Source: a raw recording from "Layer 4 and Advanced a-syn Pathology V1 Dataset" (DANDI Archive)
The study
Alpha-synuclein preformed fibrils, which seed Lewy-like aggregates, were injected into mouse primary visual cortex (V1), and neuronal calcium was imaged there in vivo to follow activity in layer 4 (3-6 months after injection) and at an advanced stage (11-13 months).

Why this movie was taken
It is a visual stimulation run (labelled DG, read as drifting gratings; stimulus times not stored) in live Thy1-jRGECO1a mouse 1160, 13 months after injection; the file does not say whether this mouse got fibrils or was a control. Two-photon imaging of jRGECO1a, a red calcium indicator in excitatory neurons that brightens when they fire; it does not label aggregates. Left: fluorescence, fixed contrast. Right: same field, rise above each pixel's 30th percentile in the clip (dF/F), black 0% to white +23%; fine speckle is noise, embossed edges are tissue motion. The clip is 150 frames over 59.6 s, an excerpt (raw frames 651-1250 of 1500, 10 Hz), 4 raw frames averaged per frame (0.4 s), rigidly aligned and smoothed, so fast events are blurred. Bleaching is not corrected. Scale not recorded; the picture may be rotated or mirrored.

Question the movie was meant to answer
Does jRGECO1a fluorescence change in this V1 field during the run, and if so where, when and for how long?

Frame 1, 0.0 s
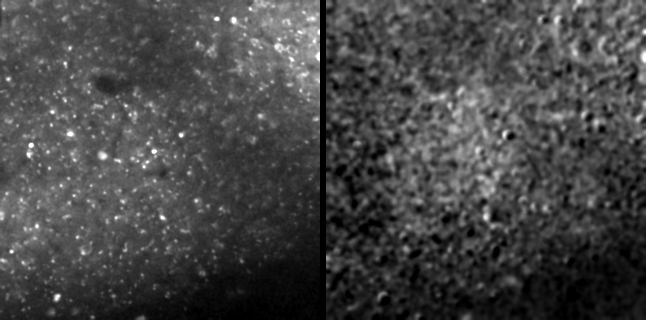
This is the visual cortex of a living mouse, where Thy1-driven jRGECO1a reports calcium in excitatory neurons. When such a neuron fires, voltage-gated channels admit calcium, the indicator brightens within tens of milliseconds, and it fades quickly once firing stops: in other Thy1-jRGECO1a mice, responses of V1 neurons to gratings fell by half in about 0.11 to 0.18 s [PMC6181368]. In healthy V1, drifting gratings excite subsets of neurons tuned to orientation and direction, while the surrounding neuropil of dendrites and axons sums the activity of many cells. The run asks whether that signalling is visible here 13 months after injection. Aggregates are unlabelled and this mouse's treatment is unknown, so pathology cannot be read from the image.

Few somata stand out: some ring-like profiles, probably cytoplasm around indicator-free nuclei, lie in the brighter corner. Elsewhere compact bright puncta dot a diffuse neuropil. They may be indicator trapped in lysosomes, as known for jRGECO1a [PMC4846379], or lipofuscin in an ageing brain; brightness alone does not make them active. The dark oval is probably a blood vessel.

At this moment the central neuropil sits modestly above its baseline in a broad, soft-edged patch, consistent with weak shared activity, though a slight focus shift or bleaching could contribute. No soma shows a clear transient; the paired light-dark spot in the close-up is a punctum displaced by tissue motion.

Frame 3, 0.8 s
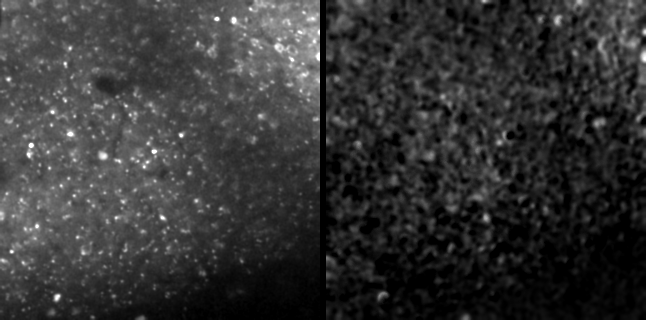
The neuropil's shared calcium signal is dying away: the broad central elevation weakens slightly by 0.4 s and falls to about half by 0.8 s, and the surrounding tissue dims with it. That speed is compatible with a population of neurons ending a bout of firing, as pumps and exchangers clear calcium from dendrites and axons and jRGECO1a releases it. It also makes bleaching, which I raised earlier, an unlikely main cause, since bleaching should be slower and leave no localized patch.

The spread over much of the field, with no soma rising or falling distinctly, suggests summed input and network activity rather than a few tuned cells. Without stimulus times, it could be the end of a grating response or a spontaneous or arousal-linked fluctuation. The paired edges around puncta changed too, so the tissue moved slightly, but the puncta keep nearly all their contrast, so a focus shift is unlikely to explain most of the fall. The brighter corner, where the ring-like somata lie, stays somewhat above baseline, but its persistent edges prevent calling that activity.

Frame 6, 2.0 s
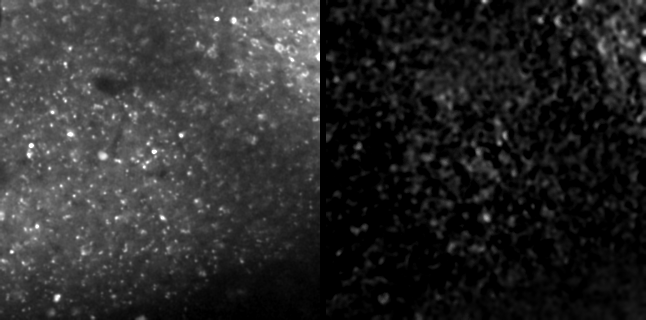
The cortex's shared signal settles in a step rather than a steady decay. A weak, diffuse elevation persists through 1.2 and 1.6 s, then drops across most of the neuropil by 2.0 s, leaving faint patches near the centre. Low-level firing probably kept calcium entering dendrites and axons until the population fell quieter together, and clearance then lowered the indicator signal. Bright puncta keep their contrast through the drop, which argues against a focus shift as its main cause. Nothing here ties it to the end of a grating.

One compact spot between the centre and the brighter corner is the best candidate so far for a local event: it is raised at 0.8 and 1.2 s, fades at 1.6 s and is gone by 2.0 s. That course suits a brief burst of firing in a small soma or process, but a dark patch beside it makes displacement of a bright structure equally possible. The corner's streaky, edged signal outlasts the drop, favouring tissue displacement there over sustained firing.

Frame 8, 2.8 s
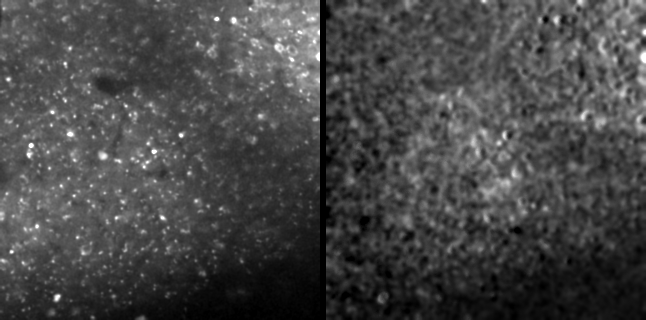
The cortex's shared calcium signal has switched back on: neuropil is only slightly raised at 2.4 s, then brightens across most of the field by 2.8 s, near the centre and toward the brighter corner alike. Many excitatory neurons probably fired within a few hundred milliseconds, letting calcium into the dendrites and axons that make up this tissue. It could be driven by a grating or by a spontaneous or arousal-linked volley; one recurrence cannot separate these. Bleaching cannot produce a rise.

Tissue movement accompanies the change: light-dark pairs sharpen around puncta, including a crescent on the central side of the place where I proposed a local event. The crescent is a separate structure, so it does not count against that event. Puncta gain far less brightness than the neuropil, so refocusing is unlikely to account for the rise, and the diffuse increase between puncta is hard to explain by sideways displacement. No soma clearly outpaces its neuropil; a small round central profile is faintly raised throughout, without a distinct transient.

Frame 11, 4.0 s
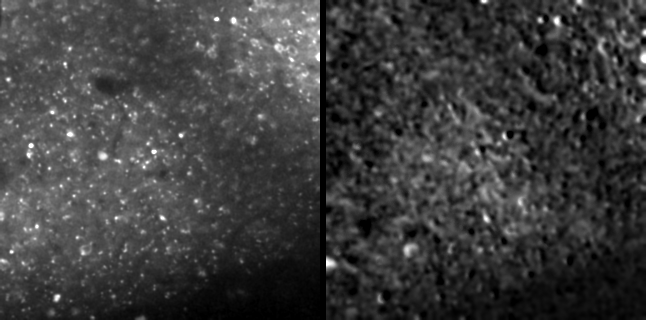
The neuropil's shared calcium signal completes its rise and then falls. It was still climbing at 2.8 s, peaks across most of the field at 3.2 s, about 10% brighter than at 2.0 s, eases at 3.6 s and drops steeply by 4.0 s, leaving a weak patch around the centre. A volley of firing lasting roughly a second, then calcium clearance and jRGECO1a unbinding, would fit. The centre stays brightest mainly because it rose highest; it loses its signal in about the same proportion as the tissue around it. This second rise and fall supports recurrent population activity, but does not tie it to a grating. Motion still contributes: a straight border beside the brighter corner at 2.8 and 3.2 s looks like a scan artefact rather than anatomy, and light-dark pairs deepen as the signal falls.

One soma-sized, ring-like profile toward the dim end of the field brightens as a crescent at 3.6 s, fills to a rounder spot and stays raised at 4.0 s while its neuropil fades. It may be a neuron firing, but displacement or refocusing remains plausible.

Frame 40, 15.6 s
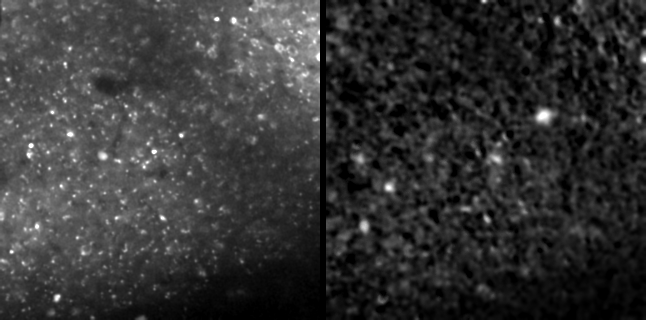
The cortical network fires a run of shared volleys, and individual neurons or their processes now stand out from them. The neuropil rises strongly by 6.8 s, again at 9.6 and 11.2 s, falls almost to its floor by 12.4 s, rises weakly at 13.2 s, drops again by 14.0 s, brightens broadly at 14.8 to 15.2 s and largely subsides by 15.6 s. The larger rises at 6.8, 11.2 and 15.2 s follow the one at 3.2 s at roughly 4 s intervals, which would suit a paced input, though lesser rises fall between them. At 10.4 to 11.2 s many puncta gain dark partners as the tissue jolts, so single sites cannot be trusted there.

At 14.8 s a beaded trail lights up toward the brighter corner, passing the place of the spot near 1.2 s; by 15.2 s a compact site at its central end flares, with three more on the side opposite that corner. The trail and neuropil have faded at 15.6 s while the trail's site and at least one other remain raised, probably because firing continued there. They lack matching dark partners, so motion explains them poorly. Several elements recur: one of the three also flared at 4.8 and 9.6 s, another at 13.2 s, and a central site was bright at 11.6 to 12.0 s. The trail is probably a dendrite or axon.

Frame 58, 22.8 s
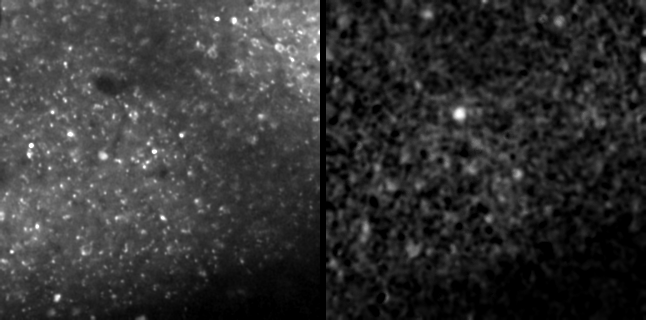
The cortical network falls quiet and then re-engages with a partly different set of active neurons or processes. After a trough at 16.4 s and a small rise near 17.6 s, the neuropil signal is moderately raised from 18.8 to 20.0 s, drops below baseline almost everywhere by 20.8 s, and returns by 22.4 s, strongest around the centre. A pause in shared firing would let calcium clear before renewed input reloads the tissue. Bright puncta keep their height while the neuropil dims around 20.4 s, so a focus shift is an unlikely cause of the dip.

As signal returns, two of the three sites that flared around 15.6 s rise again at 21.6 s. A new compact site above the centre, near the vessel, appears at 22.0 s, is very bright at 22.4 s and only slightly weaker at 22.8 s; it has no dark partner, so a burst in a small soma or thick process fits better than displacement. A short streak beside it, possibly a dendrite, fades sooner. The strong site toward the brighter corner stays quiet, so these volleys recruit overlapping but different elements. That could reflect grating tuning or spontaneous variability.

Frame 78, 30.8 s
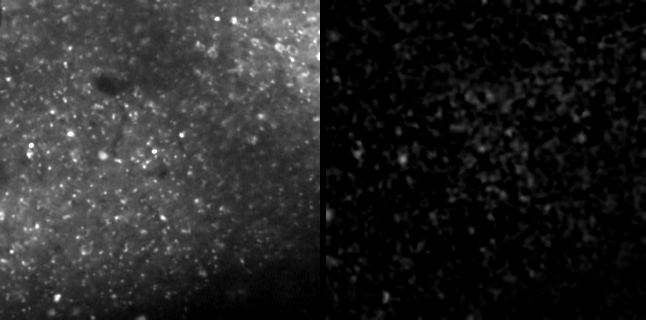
The network goes through more volleys, and different elements fire in sequence around them. The neuropil peaks near 23.6 s, sinks below baseline almost everywhere at 24.4 to 25.6 s, then builds from 26.8 to 27.6 s, about 4 s after the previous peak, mainly from the centre toward the brighter corner. A compact site there flares, saturates the display by 27.2 s and is still bright at 28.0 s. It has a short outward tail and apparently matches the site that flared around 15.6 s, so a recurrently active soma or thick dendrite is likely.

By 28.4 s that site has lost most of its signal and by 28.8 s nearly all the tissue is below baseline. Puncta barely dim, and a fall within 0.4 to 0.8 s is within reach of jRGECO1a in Thy1 mice, whose half-decay in V1 is about 0.11 to 0.18 s [PMC6181368], so the end of firing can explain it without a focus shift.

Weak activity returns by 29.6 s, now favouring the opposite side. One compact site there flares by 30.0 s and holds at 30.4 s while the neuropil is dark again, then fades by 30.8 s as weak central signal reappears. Its independence from the shared signal, with no dark partner, makes it a good candidate for local firing. The shifting sequence could reflect grating tuning or spontaneous dynamics.

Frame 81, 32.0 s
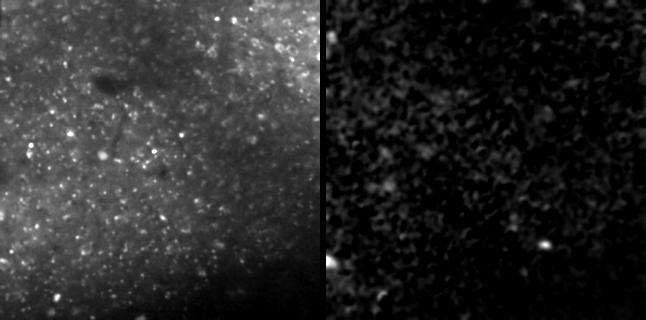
The network fires another brief volley, about 4 s after the last large one, and falls quiet, leaving a few elements active after it. Calcium signal rises across most of the neuropil by 31.2 s, strongest from the centre toward the brighter corner, then spreads its weight toward the opposite side at 31.6 s and collapses by 32.0 s. The neuropil brightens by about 10% while bright puncta keep their height, which favours calcium in dendrites and axons over refocusing or a change in illumination. Puncta dim slightly as the volley ends, so a little movement may deepen the collapse, but firing that stops and calcium that clears can account for most of it.

The recurrent site between centre and brighter corner joins only moderately and fades with the volley. A different compact site toward the dim end, which also flickered near 29.6 s, brightens at 31.6 s and stays bright at 32.0 s while the tissue around it is dark. With no dark partner, it is probably a small soma or thick process loaded by local firing. Another site persists at the field's edge, where motion is harder to exclude. One bright punctum with a dark partner was merely displaced. Such changing recruitment fits either grating tuning or spontaneous activity.

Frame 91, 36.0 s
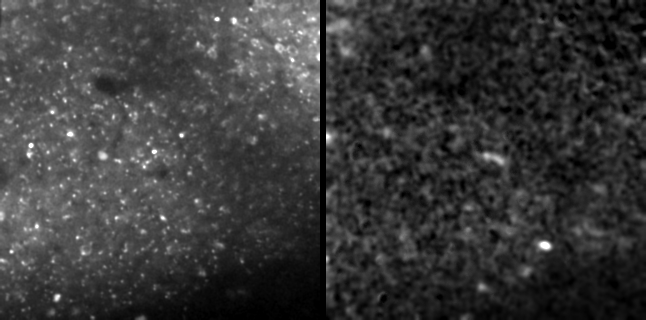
The cortical network passes through a quiet spell as deep as the one near 28.8 s, then re-engages. Nearly all the neuropil is below baseline from 32.4 to 33.2 s, while many puncta are faintly above it and remain sharp by 33.2 s. That is expected if the puncta hold calcium-insensitive material, such as lysosomal indicator or lipofuscin, while calcium falls in the surrounding dendrites and axons.

By 34.0 s the neuropil has recovered across the field. Light-dark edges dominate at 34.8 and 35.2 s, so motion obscures local activity there, though one compact site below the brighter corner, raised from 34.0 to 34.8 s without a clear dark partner, probably fired. It lies on the line of the trail that lit up at 14.8 s, so it may be a bead of the same process.

By 36.0 s the edges have eased and the elevation is even. The dim-end site that outlasted the volley at 32.0 s went dark, returned weakly by 34.8 s and is bright again, supporting a recurrently active soma or process. A short curved streak near the centre, probably a dendrite or axon segment, also lights up. Either grating drive or spontaneous firing fits.

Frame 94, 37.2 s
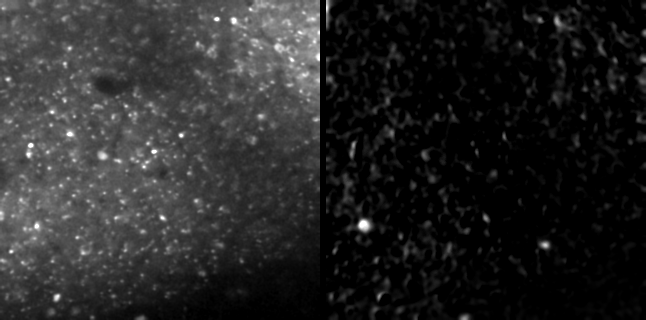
The cortical network sinks into another quiet spell while one local element switches on and another stays partly active. Neuropil signal weakens by 36.4 s and is below baseline across most tissue by 36.8 and 37.2 s, as expected if shared firing stops and calcium is cleared from dendrites and axons. Light-dark edges return, the puncta lose contrast and the vessel's dark profile looks slightly broader, so a small focus shift probably adds to the dimming.

The curved streak fades by 36.4 s and is then lost, consistent with a brief event in a thin process. The dim-end site falls from its peak at 36.0 to 36.4 s to a little over half of it by 37.2 s. jRGECO1a in V1 of Thy1 mice falls by half in under 0.2 s once firing ends [PMC6181368], so this element is probably still firing, at a lower rate.

Against this silence, a compact site on the side opposite the brighter corner appears at 36.4 s, saturates by 36.8 s and stays bright. It has no clear dark partner, so local firing is likely, and it sits at or close to one of the sites that flared at 15.2 and 21.6 s. It lies at or beside a bright punctum, so not all puncta need be calcium-insensitive deposits; some may be small somata or processes. Its timing fits grating tuning or spontaneous firing.

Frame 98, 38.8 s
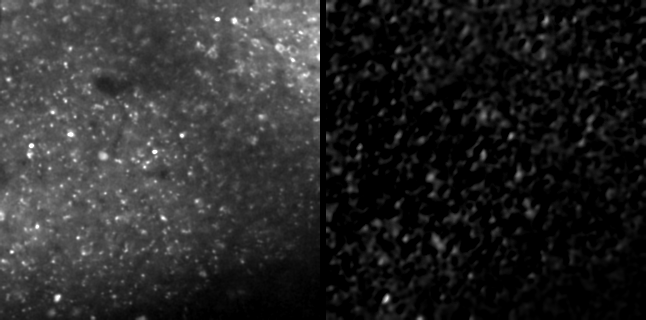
Individual elements fire in staggered fashion over a weak network signal, then all go dark together. The neuropil recovers slightly by 37.6 s, mostly on the side opposite the brighter corner, as a new compact site left of centre flares; another appears near the field's edge by 38.0 s. The saturated site from 36.8 s is only beginning to fade, and the dim-end site brightens again slightly, so its firing has continued. Separate onsets without dark partners favour local firing in small somata or thick processes.

By 38.4 s the neuropil and all these sites collapse, with only the newest central site clearly, though weakly, traceable. Such a loss within 0.4 to 0.8 s is not too fast for jRGECO1a in Thy1 mice, so firing may simply have ended in these elements together. But the embossed edges change at the same step, so the tissue moved, and some signal may have left the plane. Weak, patchy neuropil signal returns by 38.8 s but the sites do not, which leaves both readings open.

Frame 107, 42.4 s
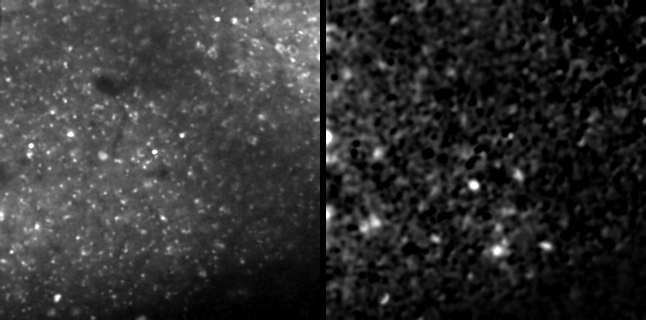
The network fires one brief volley, falls into a deep quiet spell, and then individual elements switch on before the shared signal returns. Neuropil calcium rises across most of the field at 39.2 s, has fallen by 40.0 s and is below baseline almost everywhere at 40.8 s. Puncta there form streaks that share one direction, so the tissue moved and a focus shift may deepen the dimming.

Against that silence, a compact central site emerges at 41.2 s and saturates by 41.6 s, as another toward the dim end brightens. Both stay compact as the streaks fade and lack a matching dark partner, so local firing in small somata or thick processes is likely. By 42.4 s the neuropil partly recovers, mainly away from the brighter corner. The central site persists, the dim-end one weakens, and another flares nearby, with a pair farther out. This order suggests that a few elements fired ahead of wider recruitment, by gratings or spontaneously. The edge sites remain ambiguous because motion changes what enters the field.

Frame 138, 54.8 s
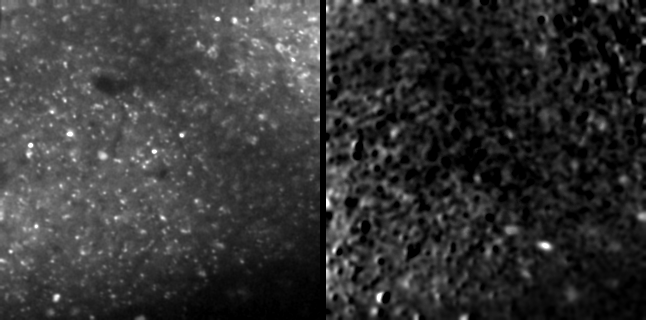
The cortical network shows only weak volleys while a few elements fire on their own schedules. Neuropil calcium fades by 44.4 s, is slightly raised around 46.0 s and reaches one of its lowest levels at 50.0 to 50.4 s; it partly recovers by 51.2 s and is low again at 52.0 s. Streaks share one direction there, so movement or refocusing may deepen that dip. Only weak signal follows until 54.8 s, when neuropil brightens mainly on the side opposite the brighter corner. Dark gaps around displaced puncta make that rise less certain.

The dim-end site fires strongly near 44.0 s, as the neuropil wanes. A site on the side opposite the brighter corner, at or close to the one that fired at 36.8 s, flares at 47.2 to 48.8 s in nearly dark tissue. The central site that fired at 42.4 s is active again at 51.2 s. Another element on the opposite side flares with it, survives the dip and fades over about two seconds, much slower than jRGECO1a's own decay, which suggests tapering firing.

The dim-end site re-emerges by 52.8 s, peaks near 54.4 s and remains bright at 54.8 s. Two seconds exceeds a single jRGECO1a transient, so repeated spikes in a small soma or thick process are likely. Its independence suggests selective drive, either grating-tuned or spontaneous.

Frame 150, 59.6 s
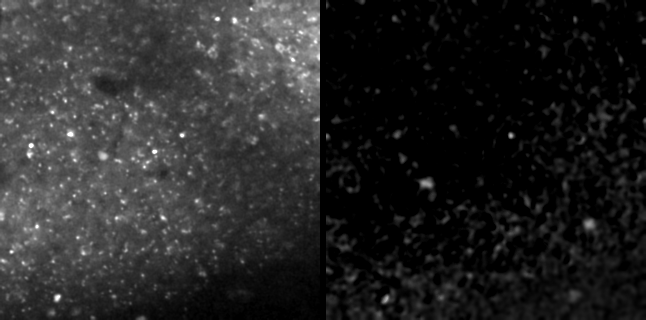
The cortical network falls quiet, fires one more brief volley about 4 s after the rise at 54.8 s, and falls quiet again, while one local element stays active through the first lull. Neuropil calcium persists at 55.6 s, mainly away from the vessel, is below baseline nearly everywhere at 56.4 and 57.2 s, recovers broadly by 58.8 s and is low again by 59.6 s. Movement around puncta is strong here, but their height hardly changes across the rebound, so the volley itself is probably real. The tissue around the vessel and centre has dimmed slowly over the clip, by bleaching or drift, which is part of why it looks darkest now.

The dim-end site peaks again at 56.0 s, stays raised through 57.6 s, weakens by 58.0 s, brightens a little with the volley at 58.8 s and is lost by 59.6 s. Counted from 52.8 s it has been active for about six seconds in several peaks, far beyond one jRGECO1a transient, so repeated bursts of spikes in a small soma or thick process are likely.

In the final lull, a compact site left of centre appears, at or close to the one that flared at 37.6 s, and another emerges where a soft patch lay at 58.8 s. Neither has a dark partner, so local firing is plausible, though each is too brief here to confirm. The field clearly carries shared and local calcium activity.

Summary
In this V1 field, jRGECO1a reports calcium entering excitatory neurons as they fire, then fading as calcium is cleared. The neuropil, a mesh of dendrites and axons, rises and falls together by about 4 to 10% in brief volleys, with the larger peaks near 3.2, 6.8, 11.2, 15.2, 20.0, 23.6, 27.6, 31.6, 36.0, 39.2, 54.8 and 58.8 s and weaker ones near 42.4, 46.0 and 51.2 s. These follow a rhythm of 4.0 s, clearest in the first 40 s and weaker later. Between volleys the signal drops to its floor, deepest near 24.8, 28.8, 32.4 and 50.0 s. Compact elements, probably small somata or thick processes, fire within or outside these volleys. One between the centre and the brighter corner flares at 15.2 and 27.2 s, with a beaded process running outward; a central one fires at 41.2-42.8 and 51.2 s; a dim-end one fires many times and stays active from about 52.8 to 59.2 s.

The edge kymograph shows common bands at several volleys. Its long-lived stripes fade after about 23 s and give way to stripes at neighbouring positions, as expected from slow tissue drift rather than sustained firing. The tissue dims slowly over the clip, most around the vessel and centre, so drift or bleaching also shifts the baseline.

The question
The movie answers it largely. Fluorescence does change: across most of the neuropil for roughly 0.5 to 2 s per volley, and at compact sites for under a second to about six seconds (15.2-16.0, 27.2-28.0, 36.4-38.0, 41.2-42.8, 43.6-44.4, 47.2-48.8 and 52.8-59.2 s). Most volleys are not focus shifts or lamp changes: bright puncta keep nearly the same height while neuropil brightens around them, and tissue movement does not share the 4 s rhythm. Movement does add to some dips (10.8, 36.8, 40.8 and 55-57 s), and the field's edge is unreliable. The 4 s rhythm is stronger than chance for a signal this irregular. It also appears in four of the five other grating recordings compared, strongly in two and weakly in two, but not in another run of this mouse from the same month. A shared clock of that kind makes the grating schedule the likeliest driver, and neuropil in V1 is known to respond to gratings [PMC5519560]. Without stimulus times this stays an inference, and no single volley can be assigned to a grating. Treatment and pathology cannot be judged.

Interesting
1. Shared volleys recur about every 4 s. I am confident of the rhythm and fairly confident, not certain, that it follows the stimulus; a slow cortical rhythm or arousal is less likely to hold the same period across mice. Stimulus times, a blank-screen run and pupil and running records would settle it.

2. Some compact elements fire while the neuropil is quiet, and the dim-end one does not follow the 4 s rhythm. In Thy1-jRGECO1a mice the indicator's response falls by half in about 0.11 to 0.18 s [PMC6181368], so its six seconds of activity mean repeated spiking. This could be selective tuning, spontaneous bursting or abnormal calcium handling in a stressed neuron. I am moderately confident that the activity is local. Repeated grating trials, faster imaging and a z-stack identifying soma or dendrite would test it; comparing known fibril and control mice would test abnormality.

3. Many puncta hold steady as neuropil dims, while at least one site at or beside a punctum flares (36.8 s). They may mix lysosomal indicator, described for jRGECO1a [PMC4846379], or lipofuscin with living processes. I am fairly sure that most are calcium-insensitive, unsure what they are. Emission spectra and post-mortem LAMP1 staining matched to the field could sort them.

